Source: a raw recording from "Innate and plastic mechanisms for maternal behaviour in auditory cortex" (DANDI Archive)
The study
The authors image calcium in excitatory or inhibitory neurons of the auditory cortex of female mice during pure tones, recorded pup distress calls, and calls morphed faster or slower. They ask how much of the cortex's sensitivity to pup calls is innate and how experience with pups and oxytocin shape it. 'Prototypical' calls have the most common interval between syllables.

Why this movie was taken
It is a baseline recording from mouse NV28 (C57BL/6), a pup-naive virgin female, before co-housing with a mother and litter; the same mouse was also recorded after co-housing. Two-photon imaging in vivo of a calcium indicator (not named) in inhibitory neurons; a cell brightens as calcium rises with firing. Prototypical and non-prototypical calls were played (session name lists p26, j1a and j3a), but sound times are not stored. One grey panel, 0.256 s per frame, 59.14 s, excerpted from raw frames 66-299 of 1220. Running mean of 3 frames (0.8 s), slight smoothing, fixed contrast; no motion or bleaching correction. Scale not recorded; view may be rotated or mirrored.

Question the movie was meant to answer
Do inhibitory neurons in a naive female's auditory cortex change calcium while pup calls are played, and if so which cells, when and how strongly?

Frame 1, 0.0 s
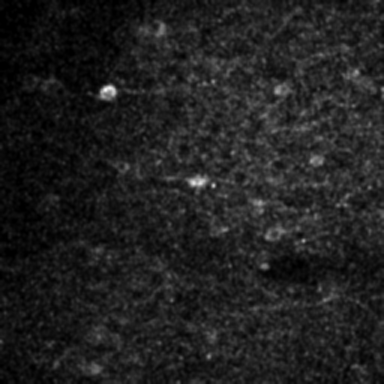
Sparse inhibitory neurons of the auditory cortex sit here among unlabelled, mostly excitatory neurons, whose firing they restrain through GABA. Sound reaches this circuit from the thalamus and neighbouring cortex; when an interneuron spikes, voltage-gated channels admit calcium, which binds the indicator and brightens the cell. In other work, inhibition in auditory cortex sharpens the timing and selectivity of responses, and pup experience together with oxytocin reshapes its balance with excitation. This recording asks what these cells do when a female who has never met pups hears calls with common or altered syllable intervals.

At the outset the population looks mostly quiet, with about ten dim somata barely above a mesh of labelled dendrites and axons. Several somata are rings, as expected when the indicator stays in the cytoplasm and out of the nucleus. Two neurons stand out: a round cell with a thin process leaving it, and a spindle-shaped cell drawn out into a neurite, a bipolar look that hints at, but cannot establish, an interneuron subtype. Their brightness could mean ongoing firing, strong indicator expression or better focus; one frame cannot separate these. The dark oval beside a small bright body is probably a blood vessel, which excludes indicator.

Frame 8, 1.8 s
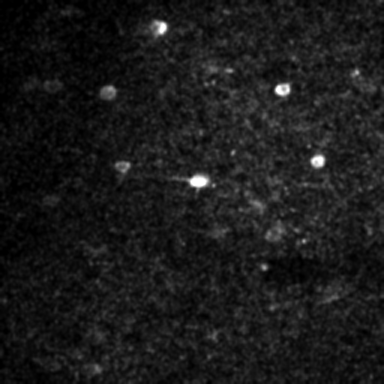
A subset of the inhibitory neurons takes up calcium almost together, probably because shared excitatory drive makes them spike in bursts. Two ring-shaped cells, one nearer and one farther from the vessel, the spindle-shaped cell and a cell at the opposite border all brighten: the nearer ring cell starts by 0.5 s and the others by 0.8 s. Both ring cells roughly triple by 1.5 s and briefly lose their dark nuclei in the glare, yet hold their place and outline, as expected of calcium entry rather than refocusing. The spindle cell had been fading and then climbs to a plateau near 1.8 s, with its neurite standing out, so its brightness is not just strong expression. A small triangular neuron peaks at 1.5-1.8 s. Most are still bright at 1.8 s, as slow calcium clearance and indicator unbinding, or continued firing, would allow.

The round neuron instead dims steadily, starting before the others rise; recovery from earlier firing or inhibition by other interneurons could explain this. The ring cell near the vessel changes little, so recruitment is selective. A call could supply the common input, but so could spontaneous cortical activity or a change in arousal. Background fibres also fade, so a slight focus shift may contribute to some changes.

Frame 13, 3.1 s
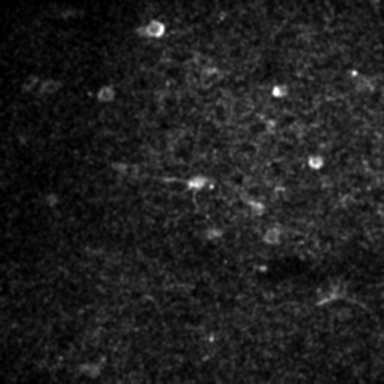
The recruited neurons start clearing calcium as their bursts end, and tissue movement then blurs the later part of the decline. The spindle-shaped cell and the small triangular neuron are already dimming by 2.3 s, and the two ring cells have lost part of their gain by then too, while their outlines are still largely intact. Pumps and exchangers removing calcium, followed by indicator unbinding, would produce such a decline over a second or two.

From about 2.6 s the imaging plane seems to move through the tissue. The triangular soma dissolves into a faint smear, the round neuron turns from a disc into a ring around its nucleus, and the cell at the opposite border opens from a crescent into a full ring. A branch below the spindle cell and an arched neurite beyond the vessel also emerge, and cells drift slightly together. Movement of the mouse is a likely cause.

The brightening of these dendrites is therefore weak evidence of activity. The near-simultaneous somatic rise came more than a second before this displacement, with the cells holding their outlines, so a shared burst remains its best explanation.

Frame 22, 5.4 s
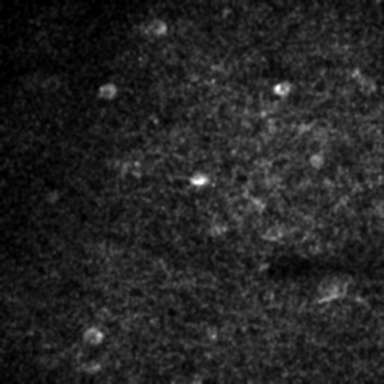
One inhibitory neuron probably takes up calcium here while the tissue is still moving through the imaging plane. A soma barely visible at 3.1 s, across the field from the crescent-shaped border cell, brightens about fourfold or more from 4.6 s into a distinct ring. Its dim oval neighbour stays much the same, so a burst explains this better than refocusing alone.

Most other changes cannot yet be read as firing. The round neuron fades until about 4.6 s and then returns as a ring, the crescent-shaped border cell loses its clear ring, and neurons shift slightly together, which supports movement of the brain, perhaps as the mouse moves.

The spindle-shaped neuron fades until about 4.4 s and loses its neurite, then flares by 5.1 s as a compact oval. The ring cell farther from the vessel doubles in the same half-second. The two could share a second burst, as at 0.5-1.5 s, but the ring cell beside the vessel and the round neuron also come back into view at that moment, so refocusing could explain much of it. Without sound times, none of this can be tied to a call.

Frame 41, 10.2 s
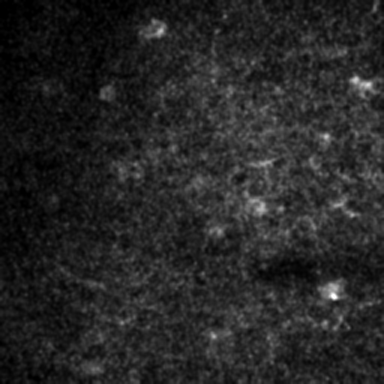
The brain tissue keeps rocking through the imaging plane, probably with the animal's movements, so little of this change can be assigned to firing. The spindle-shaped neuron fades almost to background by 6.9 s, returns elongated at 7.7 s, weakens, flares as an oval at 9.5 s and is nearly gone at 10.2 s. The ring cell farther from the vessel also almost disappears at 6.9 and 10.2 s, and at both times similar neurites appear between the spindle cell and the ring cell nearer the vessel, as if the plane had revisited one depth. Calcium clearance alone would not expose the same neurites twice.

The ring that appeared across the field is the exception, and is probably clearing calcium. It peaks near 5.9 s and falls to about a third by 7.9 s, keeping its outline while the oval cell beside it hardly changes. Calcium extrusion and indicator unbinding over a second or two would fit this smooth decline.

By 10.2 s the neuron beyond the vessel shows a bright, compact soma, and a cell near the edge of the field brightens. Both could be firing, but they do so as the plane shifts.

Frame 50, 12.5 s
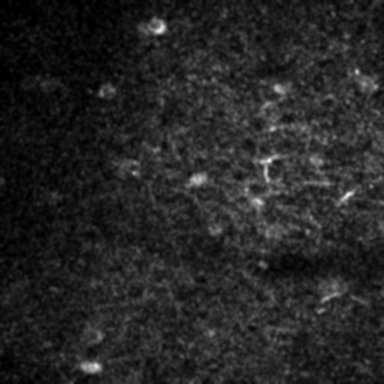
An oval inhibitory neuron at the far border probably takes up calcium while the imaging plane slides to another depth and stays near it. It brightens from 10.8 s to about three times its level at 10.0 s, although much the same neurites were in view then, so refocusing explains its rise poorly.

Elsewhere the neurons mostly show different parts of themselves. Between the spindle cell and the ring cell nearer the vessel, a neurite shown at first only as a short bar gains a stem by 10.8 s. The stem nearly vanishes at 11.3 s, then the whole T-shaped branch point returns sharply from 11.8 s. Calcium could light a branch, but this in-and-out pattern fits dendrite or axon crossing the plane. The neuron beyond the vessel loses its bright soma to a diffuse blur while a thin neurite sharpens across it, so its earlier brightness now looks more like focus than firing. The crescent-shaped border cell again opens into a ring around its nucleus.

The spindle-shaped neuron, the central soma of the field, reappears from about 11.0 s, but only to the level it had at 9.7 s, so focus could account for this. No call response can be claimed.

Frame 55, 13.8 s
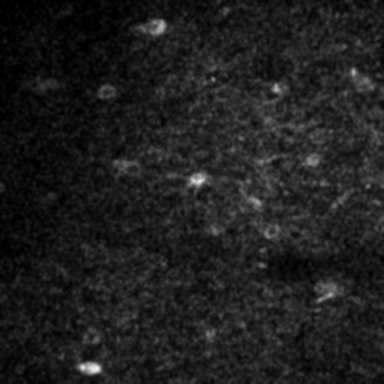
The oval cell at the far border reaches the peak of a likely calcium transient as the tissue leaves the depth that held the branching neurite. It saturates near 13.3 s, about five times its brightness at 10.0 s when similar neurites were in view, and is already slightly dimmer by 13.8 s. A burst explains this far better than focus. The central soma brightens by 13.3 s and dims again by 13.8 s; its short processes emerge at the same time, so firing there is possible but less certain.

The plane meanwhile moves to cut through cell bodies. The T-shaped branch point stays sharp until about 13.1 s, then fades, leaving only a trace of its crossbar by 13.8 s. A second, obliquely running neurite fades alongside it. As they go, a soma beside the vessel and another beyond the branch point resolve into rings around their nuclei. Loss of calcium would not sharpen nuclei elsewhere, so movement explains most of this. The neuron beyond the vessel regains a compact soma, then shows an oblique neurite again, also consistent with changing depth.

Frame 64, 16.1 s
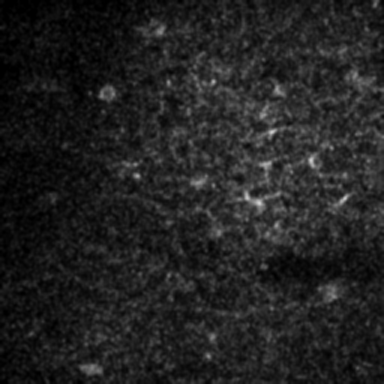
The oval cell at the far border is probably clearing calcium, while the tissue appears to slip back from a depth of cell bodies to one of neurites. The oval cell declines from its peak near 13.3 s, losing over a third by 14.8 s while the other somata are still in good focus. Extrusion of calcium after a burst fits this early, fairly smooth fall better than defocus.

The central soma keeps bright longer: it peaks around 14.3 s as its short processes shrink from view and fades after 14.8 s. From 15.4 s the T-shaped branch point returns in its former place, with several other dendrites or axons around it. The ring by the vessel dissolves, and the one beyond the branch point becomes a crescent. The central soma's fall overlaps this depth change, so ending firing and defocus cannot be separated there. Because the two somata peak about a second apart, they give no sign of a shared drive.

The sharpening neurites are not evidence of dendritic calcium entry.

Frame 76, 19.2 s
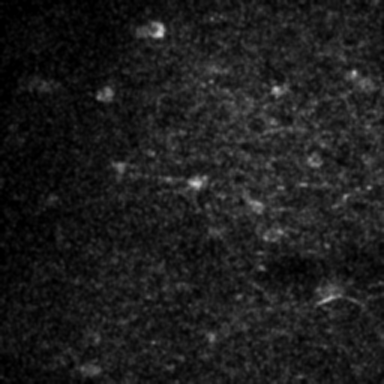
The tissue moves from a depth of neurites back to one of cell bodies, and most inhibitory neurons change brightness as that happens. The T-shaped branch point holds until about 17.7 s and is gone by 18.2 s. The soma beyond it passes from a crescent through a bright spot to a faint ring, and the cell beside the vessel becomes a ring again. The arched neurite beyond the vessel returns as the crescent-shaped border cell brightens around its nucleus, a pairing also seen near 3.1 s, so the plane may be revisiting a similar depth.

The small triangular neuron, which joined the first burst, is the best candidate for calcium entry. It begins to brighten by 17.4 s, while the branch point is still sharp, peaks near 18.4 s at about three times its level at 16.1 s, and then partly dims. The round neuron brightens more gently with it.

The central soma stays dim until 17.9 s, then brightens by 18.9 s and stays fairly bright, with a long thin process now visible. A burst could admit calcium this quickly, but the process emerging points to refocusing as well. The oval border cell dims over the same second, so its activity is not tied to the central soma's.

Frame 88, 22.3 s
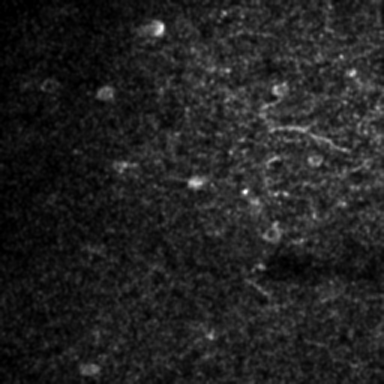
The central soma shows a likely calcium transient, its clearest since the joint rise at the start. It brightens from 19.2 s to a peak near 20.2 s, then dims clearly by 21.2 s and more slowly after that. A short burst, followed by calcium extrusion and indicator unbinding, would fit this. The soma falls while the neighbouring ring-shaped cell stays a ring, so defocus explains the decline less easily. Its rise does overlap a depth change. The small triangular neuron brightens with it, nearly doubling by 20.5 s and fading by 21.8 s, as it did at 0.5-1.8 s, so the two may share drive, while the two ring cells that also joined that first rise stay dim.

The tissue meanwhile drifts again: the arched neurite beyond the vessel disappears as other processes emerge. A ring-shaped neuron beyond the central soma, on the side away from the vessel, shows a short process from about 20.2 s. By 22.3 s a kinked path links it to a long neurite, probably its own dendrite or axon. This is too fast for growth, and its piecemeal appearance favours entry into the plane over calcium spreading along it.

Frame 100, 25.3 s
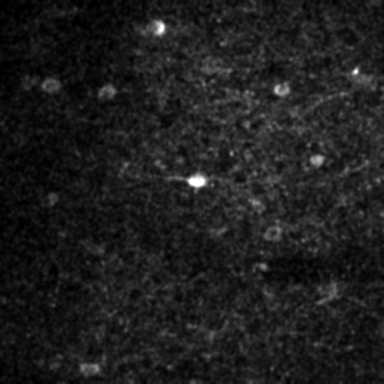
Three inhibitory neurons brighten one after another, which suggests staggered bursts rather than one common volley. The ring-shaped cell nearer the vessel goes first: it rises from about 22.8 s, peaks near 23.6 s and has lost half its brightness by 25.3 s, as a brief burst followed by calcium clearance would produce. Its dark nucleus fills in as it rises and the long neurite leaves view, so a shift onto its cytoplasmic cap could explain part of this. The ring-shaped cell farther from the vessel brightens by about half from 24.1 s, peaks near 24.8 s and is dimming by 25.3 s.

The central soma comes last. It is lowest near 24.6 s, then more than doubles by 25.3 s with its thin process. Calcium entry is possible, but a short neurite fades and a paired cell at the opposite border sharpens as the soma flares, so refocusing probably contributes. These are three of the cells that rose together at 0.5-1.5 s, now out of step, so whether they share drive stays open.

At 22.8 s the long neurite continues past the ring-shaped neuron I had linked it to, so it may belong to another cell.

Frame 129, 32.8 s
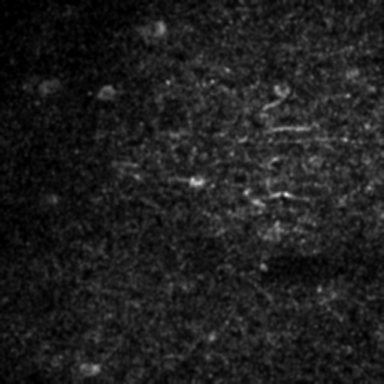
The central soma dims and flares again, but several neurons follow the same course, so repeated bursts and movement of the tissue are hard to separate. The central soma dims sharply by 26.9 s, partly recovers by 27.9 s, flares at 28.4-28.9 s, drops by 29.7 s, rebounds briefly and fades through 31.2 s. The crescent-shaped cell at the border beyond it, away from the vessel, and both ring-shaped cells that had fired earlier show smaller dips near 27 s and rises near 28.5 s. Shared excitatory drive could recruit them together. Yet the fibres and paired border cell in view at the flare resemble those at 25.3 s, when the central soma was also bright, so the plane may simply have returned to the same depth.

From 30.2 s the plane probably drifts again. A long neurite first appears faintly, then several neurites stand out together at 32.8 s, while the ring cell beside the vessel dissolves, much as near 15.4 s. That favours movement over dendritic calcium entry. The process of the ring-shaped neuron farther from the vessel reappears, reaching toward the long neurite without visibly joining it, so their connection remains unresolved.

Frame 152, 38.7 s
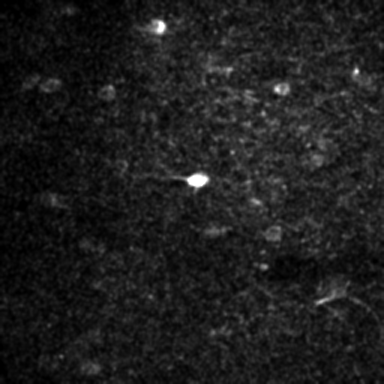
The central soma brightens strongly and for several seconds, probably through both bursting and a return to better focus. It stays modest through 34.8 s, brightens sharply by 35.8 s and is brightest at 38.7 s, its thin process visible beside it. The first step overlaps a depth change: the branch point and long neurite fade by 34.8 s, then neighbouring somata resolve into rings. During the later climb the fibres again come to resemble those seen at its flares near 25.3 and 28.7 s, so depth may add to it. Yet it ends brighter than at either flare, and the ring cell beside the vessel stays much the same, so some calcium entry remains likely. The soma saturates the display, so its peak is underestimated.

The crescent-shaped border cell changes most in proportion: it is faint at 34.3 s, steps up by 35.3 s and climbs steeply from 36.9 to 38.7 s, about sixfold in all. The ring-shaped neuron that had shown a process nearly doubles between 37.9 and 38.7 s. Shared excitatory drive could recruit them, perhaps a call or spontaneous activity. The ring cell nearer the vessel does not join, and an oval cell at the opposite border dims. But the arched neurite beyond the vessel strengthens and other fibres emerge, so tissue movement probably contributes to this apparently joint rise.

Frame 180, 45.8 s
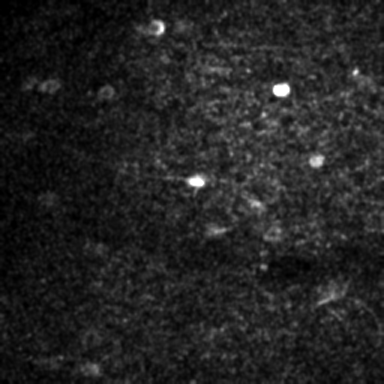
Three inhibitory neurons brighten together by 45.8 s, and they are three of the cells that rose together at 0.5-1.5 s, so shared excitatory drive probably recruits the same part of this population again. The central soma first dims from 39.9 to 41.0 s, recovers by 42.0 s, then reaches its lowest level near 43.5 s, through ending bursts, defocus or both. From about 44 s it rises again, along with the ring cell nearer the vessel, which peaks near 45.3 s, and the ring-shaped neuron farther from it. That neuron changes most: it goes from faint to saturating within about 2.3 s, more than five times brighter, while keeping its position and outline, which favours a strong burst over refocusing. Its dark nucleus is lost in the glare. Both ring cells far exceed their level at 38.7 s, when similar fibres were in view; the central soma does not, so its part in this burst is less certain.

Surrounding neuropil brightens too, possibly reflecting local network activity. Recruitment looks selective, because the ring cell beside the vessel, the crescent-shaped border cell and the ring cells on the opposite flank do not share the surge.

Fibres beyond the vessel fade near 43.5 s and partly return, so movement may exaggerate the dip and rebound. A call or spontaneous activity could supply the drive.

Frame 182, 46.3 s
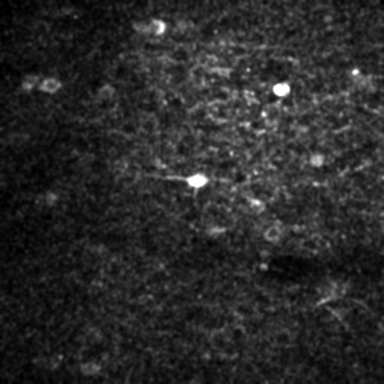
The three-cell surge starts to split, and a further inhibitory neuron may be joining it. One of a pair of ring-shaped cells at the opposite border, faint until now, roughly doubles by 46.3 s around its dark nucleus. Calcium entry could do this, but separate fibres emerge from the neuropil as it does, so focus is changing too.

The central soma keeps brightening. Its saturated body widens by 46.1 s and again by 46.3 s, and the thin process on one side becomes a thick, continuous line, with a faint one opposite. Calcium entering the dendrites during a sustained burst could do this, or better focus. The neuron farther from the vessel stays saturated, so any further rise or early decline is partly hidden. The third cell, nearer the vessel, dims, consistent with an ended burst and calcium clearance.

The brighter process is therefore weak evidence of dendritic calcium entry, and the neuropil brightening I linked to network activity may owe more to movement. The strong rises of the two ring-shaped somata remain better supported.

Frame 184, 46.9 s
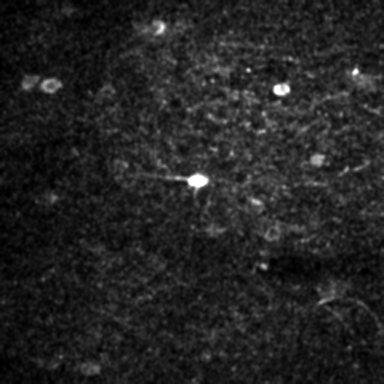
The neuron farther from the vessel has probably passed its calcium peak, while a new neuron at the opposite border takes up calcium. The brighter of the paired ring cells there is now more than twice as bright as at 45.8 s and nearly three times its level at 38.7 s, when the arched neurite and similar fibres were also in view. Its ring keeps the same shape and place, so a burst explains this better than a return to focus, and the drive that recruited the three cells may have reached it about a second later.

The farther cell keeps its place and outline, but its saturated interior develops a dim spot at 46.6 s that is clearer by 46.9 s, most likely its indicator-poor nucleus showing again as cytoplasmic calcium falls. A plane shifting toward the nucleus could also expose it. The central soma stays saturated and shows no sign of clearing. The cell nearer the vessel has dimmed since its peak, so the burst seems to end at different times in each.

The neuropil dims across much of the field, which could mean local network activity is subsiding. Yet the arched neurite beyond the vessel lengthens, so depth is changing too, and the farther reach of the central soma's process may be better focus rather than calcium spreading along it.

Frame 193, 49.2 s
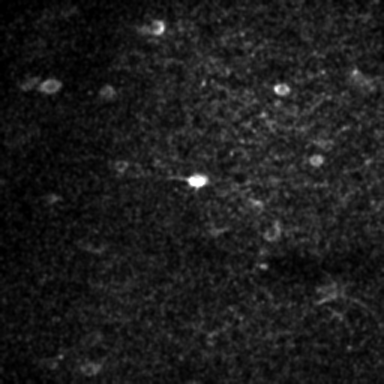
The neuron farther from the vessel is now clearing calcium, which supports the earlier reading that its burst had peaked. Its rim dims steadily along with its interior, and by 49.2 s it is again a ring around a dark nucleus. It holds its place and outline throughout, so pumps and exchangers removing calcium over about two seconds explain this better than a shift toward the nucleus alone.

The bright cell of the border pair keeps most of its gain, falling only slowly while the neuropil darkens and fibres change around it. That independence from focus strengthens the case for calcium, held up by continued firing or slow clearance. The cell nearer the vessel brightens a second time, by about half, near 47.6 s before dimming, probably another short burst.

The central soma's core still saturates, but the saturated area shrinks from 47.6 s, so a moderate decline is visible. Its processes weaken mostly between 47.1 and 48.1 s. Thin dendrites can clear calcium faster than a soma, but the arched neurite beyond the vessel fades over the same time, so movement is likely involved. The round neuron near the paired cells becomes clearer again by 49.2 s, probably through changing depth rather than new recruitment.

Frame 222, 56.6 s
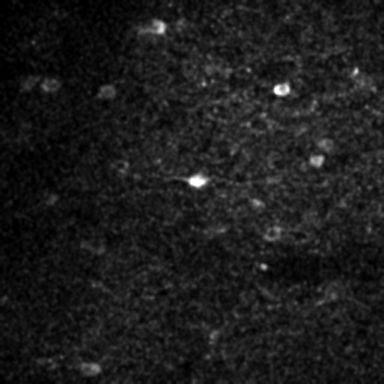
The neuron farther from the vessel completes one calcium transient and then fires a second. It keeps clearing calcium to a dim ring by 51.7 s and is still faint at 54.3 s, then rises about fourfold in a second, saturates at 55.3 s in the same place and remains bright at 56.6 s. Its dark nucleus stays visible inside the bright rim, so a new burst admitting calcium explains this better than a shift onto its cytoplasmic cap.

The cell nearer the vessel had already brightened by 53.5 s, after a low near 52.5 s, and brightens further at 55.6 s as the farther cell surges, so the two could share drive without rising strictly in step. The bright cell of the border pair has faded to its former level by about 51 s, completing a transient of roughly four seconds.

The central soma keeps a saturated core but waxes and wanes around it, dimmer at 51.7 s, brighter at 53.2 s, dim again by 54.5 s and brighter by 56 s. Its process is lost at 54.0 s and returns at 55.3 s as short fibres appear, so these swings, and perhaps much of its long brightness, may reflect depth as well as firing. The ring cell beside the vessel does not join and the border pair barely changes, keeping recruitment selective. A call or spontaneous activity could be responsible.

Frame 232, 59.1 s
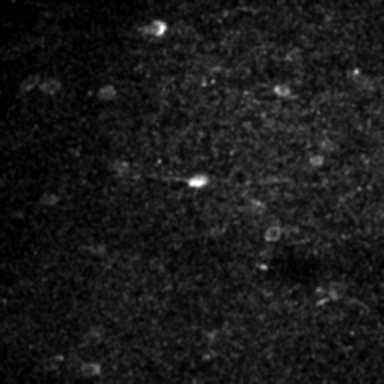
Two of the three recruited inhibitory neurons are clearing calcium, as expected when a burst ends. The neuron farther from the vessel loses its saturated rim by 57.3 s, stays a ring around its nucleus through 58.6 s, then dims further by 59.1 s. The cell nearer the vessel fades over the same first second and then changes little. Both hold their positions, so calcium extrusion and indicator unbinding explain this better than defocus alone.

The central soma dims by about a quarter, most of it now below saturation at 57.9-58.1 s, and then partly recovers by 58.9 s. Its process shortens at that same low point and then extends far again as the arched neurite beyond the vessel returns, so shifting depth explains this dip and recovery at least as well as clearance and renewed firing. The crescent-shaped border cell's brighter rim could likewise be focus.

Overall, a few neurons in this naive female probably fire in bursts, sometimes overlapping, while others show no clear transients. Without sound times, these bursts cannot be assigned to pup calls.

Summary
Auditory-cortex interneurons restrain neighbouring neurons through GABA; their spikes admit calcium, which brightens the indicator. At 0.5-1.5 s the spindle-shaped central soma, two ring-shaped cells, a crescent-shaped border cell and a small triangular neuron brighten nearly together, before any large displacement. From about 2.6 s the tissue moves repeatedly through the imaging plane, and neurites such as the T-shaped branch point (clear at 12.5 s) come and go.

Single cells still show likely transients: a ring across the field (peak 5.9 s), the oval border cell (13.3 s) and the triangular neuron (18.4 s). The ring cell nearer the vessel peaks at 23.6 s. At 44-46 s both ring cells surge again with the central soma, one of a pair of border cells follows at 46-50 s, and the ring cells brighten once more at 53-57 s. The central soma flares near 20, 25 and 28.7 s, brightens strongly by 38.7 s, falls by 43.5 s and stays bright, though fluctuating, from 45 s. Other cells, including the ring beside the vessel, show no clear transient.

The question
The movie answers this partly. Inhibitory neurons in this naive female probably do change calcium, but nothing shows that pup calls cause it, because sound times are missing. The best-supported cells are the ring cell farther from the vessel (0.8-2.5, 44.5-50 and 55-57 s), the one nearer it (0.5-3, 23.6, 45-48 and 53.5-56 s), the oval cell, the ring across the field and the paired border cell. Each exceeds severalfold its own brightness at another moment, and several do so with the same fibres in view. The central soma is less certain than it looks: about 70% of its brightness variation follows the pattern of the surrounding tissue, so much of it may be depth, although 1-2 s and 20.2 s exceed that. Saturation and focus prevent reliable amplitudes. Common and altered call intervals cannot be compared, nor can an experience effect be judged without the later recording.

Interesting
1. The same three cells, the central soma and both ring cells, rise together at 0.5-1.5 s and again at 44-46 s, and the ring cells overlap once more at 55-56 s, yet each ring cell can fire alone. They may receive common excitatory drive or be electrically coupled, as interneurons of different firing classes can be in young cortex [PMC5511827]. Confidence that the ring cells share events is moderate; the cause is a guess. Repeated calls and silence with motion-corrected volumetric imaging would separate call drive from spontaneous events.

2. The border ring and oval cell each fire once, at 5.9 and 13.3 s, when the ring-shaped pair is quiet, and the paired cell fires at 46.8 s, about a second after them, and fades over some four seconds. Recruitment is therefore mixed: a recurring group plus individual cells. Confidence is moderate. Aligning these moments to stored sound onsets would show whether different cells prefer different calls.

3. The central soma's long brightness from 45 s may be sustained firing, a plane settling on the cell, or both, since movement can shift the brain and change activity at once. It has one long process, a short thick one from its flank and a faint one opposite, so its shape does not settle its subtype. If it were a VIP cell, its activity could follow pupil dilation and running, as reported in other work [PMC9683790], though whether running activates VIP cells in auditory cortex was described as unknown [PMC8058405]. Confidence is low. A calcium-insensitive second fluorophore, subtype labelling and pupil or running records would test this.

